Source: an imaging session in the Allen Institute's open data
# Rewarded with or without a burst: a motor cortex neuron and the circuit around it

A mouse had to raise the activity of one neuron in its motor cortex to bring a water spout within reach. It succeeded on 66 of 72 trials, which looks like mastery. Yet on half of those successes the neuron produced no burst. A small brightening shared across the tissue, together with measurement noise, was enough to walk the spout in. Over fifteen minutes the neuron's bursts became no more frequent, although they tended to come sooner after the start of a trial.

The larger changes happened in other cells. The busiest cell at rest fell almost silent when the task began. Cells that had been nearly silent became active, several of them in the pause before each trial. The session shows a patch of cortex that switches strongly into a task state, with only a hint of learning in the one neuron that counted.

## The circuit and the task

Layer 2/3 of motor cortex is a network of excitatory neurons that excite one another, recruit local inhibition and drive the deeper output layers. A brain-computer interface lets an experimenter choose which of these cells matters for reward. In published work with this task, mice increased the activity of that "conditioned neuron" about 2.2-fold within 40 trials, while most neighbours changed little, and brief bursts produced most of the spout's movement (Daie and colleagues, 2026 preprint, PMC12991118).

Here, 20 hand-picked cells were followed about 125 µm deep in primary motor cortex, in a seven-month-old female whose excitatory neurons carried the calcium indicator GCaMP6s. Their fluorescence, a slow proxy for firing, was read 19 times a second. Each reading also includes light from the surrounding mesh of axons and dendrites, the neuropil. The mouse sat head-fixed in a tube. Its earlier training is not documented in these records.

About five minutes of rest were recorded before the task. Each trial waited for the conditioned neuron to be quiet for half a second. The spout then withdrew to its far position and, a fifth of a second later, a sound gave the cue. Whenever the neuron's fluorescence exceeded a threshold, the spout stepped closer, faster for brighter signals. Nine steps within ten seconds earned water, released at the next lick.

This session had one unusual addition. After every trial the rig commanded 1.1 to 3.2 seconds of blue light, filling 17% of task time, during which the cells could not be seen. The second of the two rest periods had similar interruptions, presumably the same light. Its purpose is not recorded.

All numbers below come from this one session unless another study is named. The mechanisms are interpretations.

## 1. The conditioned neuron burst on only half of the rewarded trials

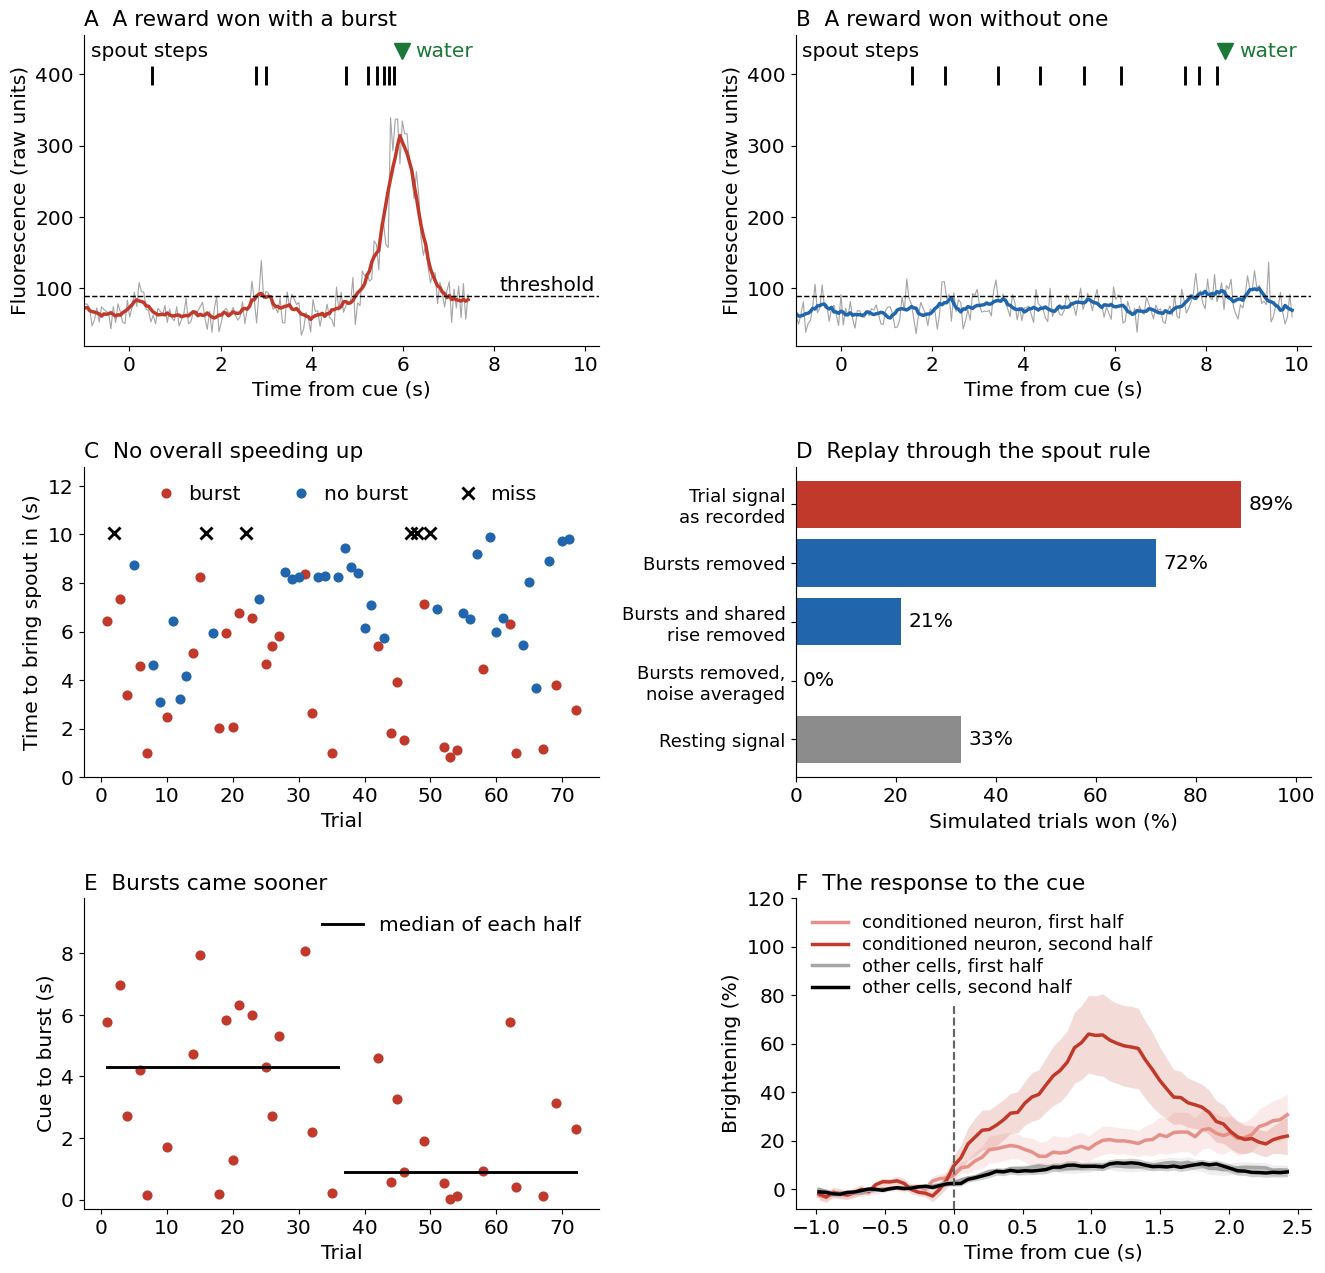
The conditioned neuron produced 36 bursts during the task. A burst here means that its fluorescence, averaged over half a second, passed about twice the resting level. A typical burst reached three times the resting level and lasted 1.5 seconds. Panel A shows one sweeping the spout in; grey is the frame-by-frame signal and colour its running average.

Every trial with a burst was rewarded, and these 33 trials took a median of 3.9 seconds. But 33 of the 39 trials without a burst were also rewarded, in a median of 7.3 seconds. On these the spout crept in step by step while the cell hovered mostly below threshold (panel B). The exact split depends on the definition: looser and stricter criteria leave 21 and 37 burst-free rewards.

The bursts were nonetheless tied to the task. They began 4.5 times a minute during trials, against 1.7 at rest (p = 0.01) and 0.9 outside trials. Eleven of the 33 winning bursts began within a second of the cue, about twice the number expected from an even rate (p = 0.02). The trial state probably brings this cell closer to firing, without making it fire dependably.

## 2. A shared brightening and noise supplied the other half

During trials, and outside bursts, the conditioned neuron's signal sat at 72 raw units, up from 63 at rest. The threshold was 90 for most of the session. Frame-to-frame noise had a standard deviation of 17, so about one frame in five crossed the threshold anyway. These fast fluctuations were essentially uncorrelated between cells, as expected of photon noise, and a single bright frame could trigger a step.

A reconstruction of the spout's stepping rule predicted the real trial durations with a median error of 0.11 seconds (r = 0.93). That allows altered signals to be replayed through it (panel D). The recorded signal won 89% of simulated trials, near the real 92%. With bursts cut out it still won 72%. Subtracting the brightening that the cell shared with its neighbours lowered this to 21%. Averaging away the fast noise instead lowered it to zero. The resting signal, with its occasional bursts, won 33%.

The slow route therefore needed both a raised floor and noise on top of it. The floor rose across the field at 59 of 67 measurable cues: 18 of 20 cells brightened significantly, the median cell by 9%, in a step largely complete within a third of a second. Only two to six cells kept a significant response without the shared part, depending on how it is removed. The conditioned neuron responded most of all, by 25%, about half of that owing to its early bursts. The brain shifted by under a micrometre across the cue, although motion was sampled only coarsely.

The likeliest source of the step is neuropil, carrying input related to arousal or movement as the trial starts. Weak firing spread over many cells, including small events in the conditioned neuron, could also contribute.

The floor also crept upwards. The cell's burst-free level rose from 69 to 74 units between the first and last quarters, along with the rest of the field, which slow optical drift could explain as well as any neural change. Without this creep the burst-free signal won only about half of simulated trials. The last 18 real trials were all rewarded, twelve of them without a burst.

## 3. Bursts became no more frequent, but moved towards the cue

The conditioned neuron burst on 9, 10, 8 and 6 trials in successive quarters of the session. Its bursts did not grow, and trials overall did not get faster (panel C; rank correlation of duration with trial number, 0.03). The experimenter raised the threshold from 84 to 90 early on, but there was no significant speeding after that either. A rewarded burst did not make the next more likely: 44% of trials following a burst trial had one, against 46% of the others.

What changed was the timing. Winning bursts came a median of 4.3 seconds after the cue in the first half of the session and 0.9 seconds in the second (panel E; rank correlation with trial number −0.42, p = 0.02). The neuron's brightening in the first second grew from 14% to 36% (p = 0.03), while the median cell's stayed at 9 to 10% (panel F). Cue-driven input may have been gaining a hold on this cell. The shift rests on few events, eight early bursts against three, so it is only a hint of learning.

The simplest explanation for so little improvement is that the neuron was under little pressure. The mouse won nine of its first ten trials, and a burst saved only about three seconds on water that usually came anyway.

A second explanation is a guess. Blue light delivered for 20% of the time has been used to activate an engineered inhibitor of CaMKII, an enzyme central to synaptic plasticity (a study of visual cortex, eLife 2022, PMC8901170). The schedule here is similar, and this mouse had received an unnamed virus. Plasticity may have been blocked deliberately, but this could equally be a control animal. The session is no evidence for an effect of light on learning.

## 4. The task changed which cells were active

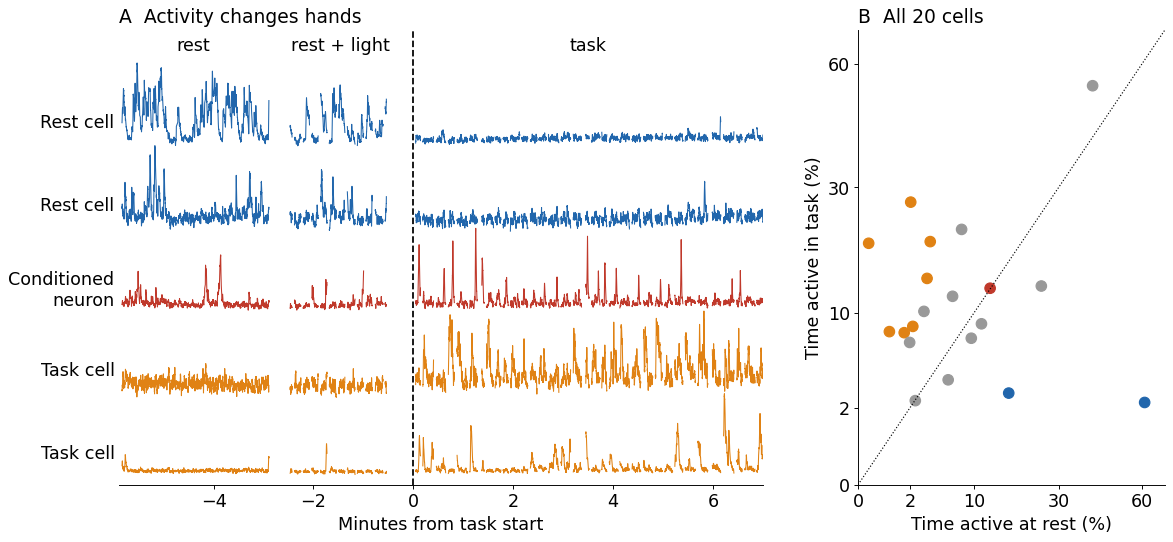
Overall activity changed little from rest to task. The average cell was active, meaning clearly above its own noise after removal of the shared signal, for 11% of rest and 13% of the task. The conditioned neuron stayed at 13% in both, a measure that counts small events as well as bursts.

Those averages hide an exchange. A cell's rank in activity at rest said nothing about its rank in the task (correlation −0.01). Ranks were stable within each state: 0.71 between the two rest periods and 0.89 between halves of the task. Seven cells became significantly more active (orange) and two less active (blue).

The most active resting cell went from 61% of the time to 2%. It was busy in the last half-minute of recorded rest and quiet from the first minute of the task, about 35 seconds later. It stayed quiet between trials too. A second cell fell from 17% to 3%. In the other direction, one cell rose from 0.1% to 20% and another from 2% to 27%.

The silenced cell had not simply left the focal plane. Its baseline brightness was unchanged, and it still produced a few large transients late in the task. Nor did light periods alone silence it, since it was active for 52% of the rest period that contained them.

A switch this fast and lasting suggests a change in input or inhibition more than gradual learning, although no later rest was recorded to show that it reverses. Behavioural state is known to alter the activity of several classes of inhibitory neuron in visual cortex (eLife 2016, PMC5030095). Something similar may hold the resting cells down here. The switch could also reflect a change of posture, since the limbs were not measured.

## 5. Most cells fell back after reward, while two stayed bright during drinking

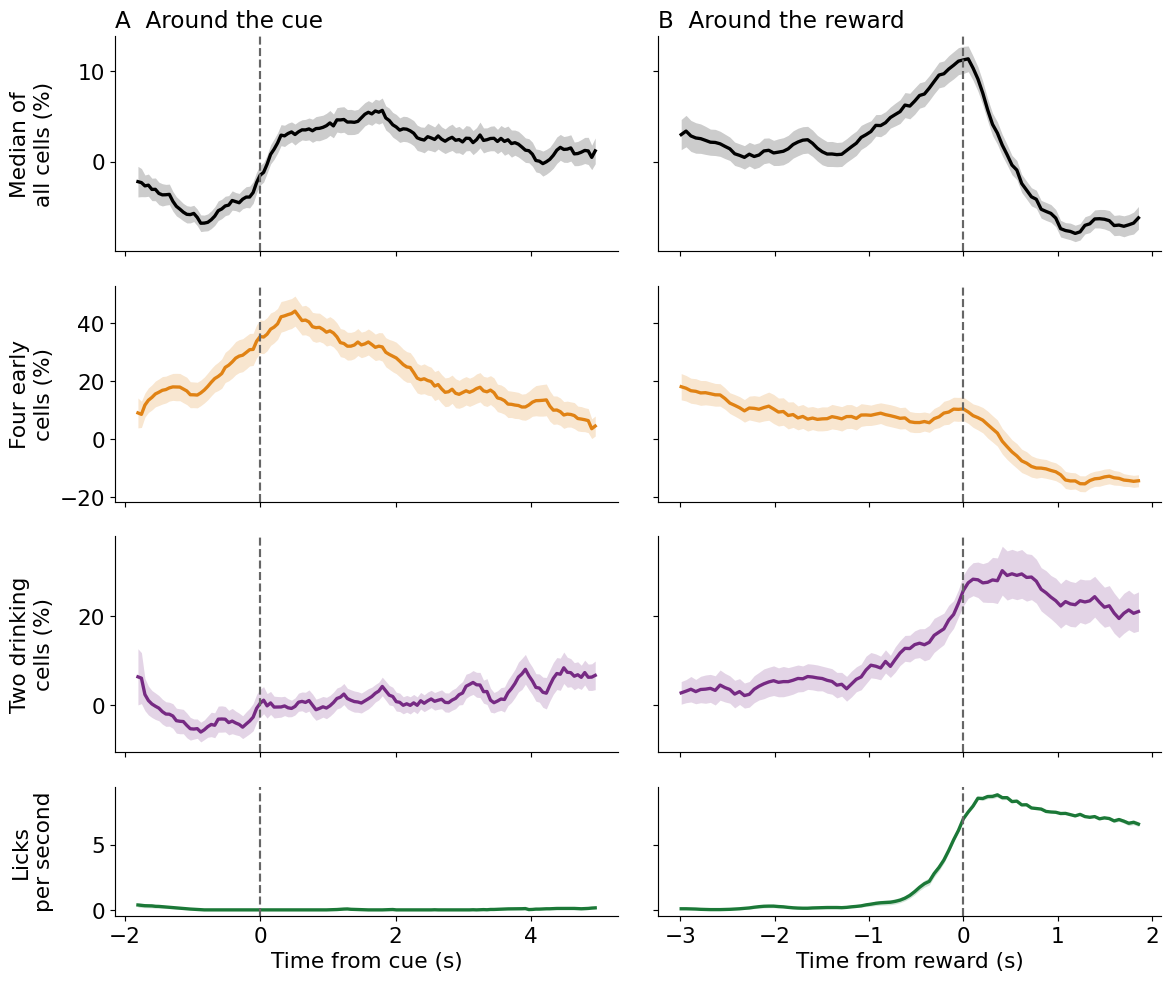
Within the task, the population ran through a regular cycle. The figure shows fluorescence relative to each cell's task median, with standard errors. The shared signal stepped up at the cue and peaked as the spout arrived, partly because bright moments are what moved the spout. It fell to a trough about a second after reward, while the mouse was licking seven times a second.

Between one and two seconds after reward, 14 of 20 cells were significantly dimmer than they had been in mid-trial, by up to 27%. For the typical cell this was simply a return to its level before the cue. Six remained dimmer after the shared signal was subtracted. The drop was as widespread on trials without a burst, so it was more than the decay of the winning event. Three cells that were active for 9 to 23% of trial time were almost never active in this drinking period.

Two cells did the opposite, staying 15% and 20% brighter. One rose mostly after the water came. The other was already bright before it, when licking had usually begun: on 49 of 66 rewarded trials the tongue touched the spout before it had finished its approach. That cell may follow mouth movements more than reward itself.

Probably the drive that sustains this area during a trial is withdrawn when the trial ends, while a minority of cells receives input related to licking or water. The brain also shifted by about 3 µm during licking, which could account for some of the smaller changes. Motion is a poorer explanation for the loss of distinct calcium transients.

## 6. The conditioned neuron had a few loose partners

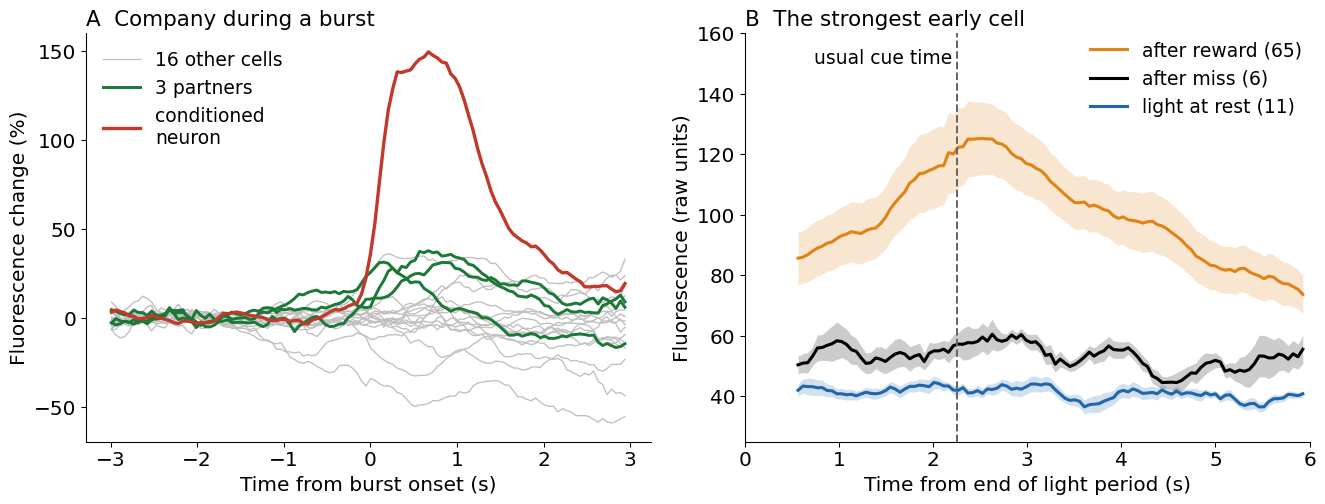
Bursts were not entirely solitary (panel A). Three cells fluctuated with the conditioned neuron beyond what trial timing, shared brightness and measured motion explained. Their correlations were 0.24, 0.20 and 0.16, against a chance limit of 0.13. They were active during 21, 16 and 18 of its 36 bursts, where chance predicts about 9, 6 and 10. Two were partners in both halves of the task, the third only in the second half.

The coupling was loose. About two-thirds of the partners' own events occurred without a burst, which argues against simple leakage of light between them. All 19 other cells together predicted 21% of the conditioned neuron's variance in held-out stretches of time. The shared signal alone predicted 14%, and brain motion none.

The same three cells had similar correlations with it at rest (0.19, 0.12 and 0.23), though so did three others that were not partners in the task. Across all pairs of cells, the resting pattern of correlations partly carried over to the task (r = 0.32, compared with 0.50 between task halves). So although the task changed who was active, it kept some of who was active together. Existing connections or common inputs are the probable cause, and correlations cannot distinguish the two.

## 7. Cells active before the cue depended on the previous trial

Four of the seven cells recruited by the task were already active in the pause before the cue. These are the "early cells" of the third figure. In the second before a trial they were 21 to 84% brighter than during the preceding drink. Their average peaked about half a second after the cue and then faded. This was more than recovery from the drinking trough: they were active for 13 to 36% of the pause, against less than 4% of rest.

Because the cue usually came 2.3 seconds after the light period ended, they could have been responding to the light going off. However, the strongest early cell did nothing after light periods at rest (panel B of the last figure), and the other three changed little.

That cell also depended on what had just happened. It was active before the cue after 34 of 60 measurable rewards and after none of the six misses (p = 0.005 for the difference in brightness). Two other early cells showed the same bias (each p < 0.05), and the fourth did not. Six misses, three of them close together, make this a tentative result.

Neurons active before trial onset are of special interest in this task. Daie and colleagues found that connectivity changes during learning were concentrated in them, and proposed that learning reroutes their preparatory activity towards the cells controlling the conditioned neuron. Here the early group did not significantly predict a burst (p = 0.12) or the duration of the coming trial (rank correlation 0.14).

One reading is that a preparatory signal was available but never became linked to the conditioned neuron. The dependence on reward suggests a plainer one: these cells may accompany what the mouse does after drinking, such as shifting its paws or grooming. Licking typically stopped about 3.4 seconds before the next cue, leaving time for either.

## What this circuit was doing

The clearest changes in these 20 cells followed the animal's state. Some cells belonged to rest, some to the pause and start of a trial, and two to drinking. The conditioned neuron took part as an occasional burster with a few loose partners. Over 66 rewards its bursts grew neither larger nor more frequent, but tended to move towards the cue.

A hand-picked sample from one mouse cannot give the proportions of these groups in motor cortex. It does show that a high success rate need not mean control of a single neuron. When a broad brightening and noise are enough to earn the reward, the circuit may have little reason to find the one cell that the experimenter chose.

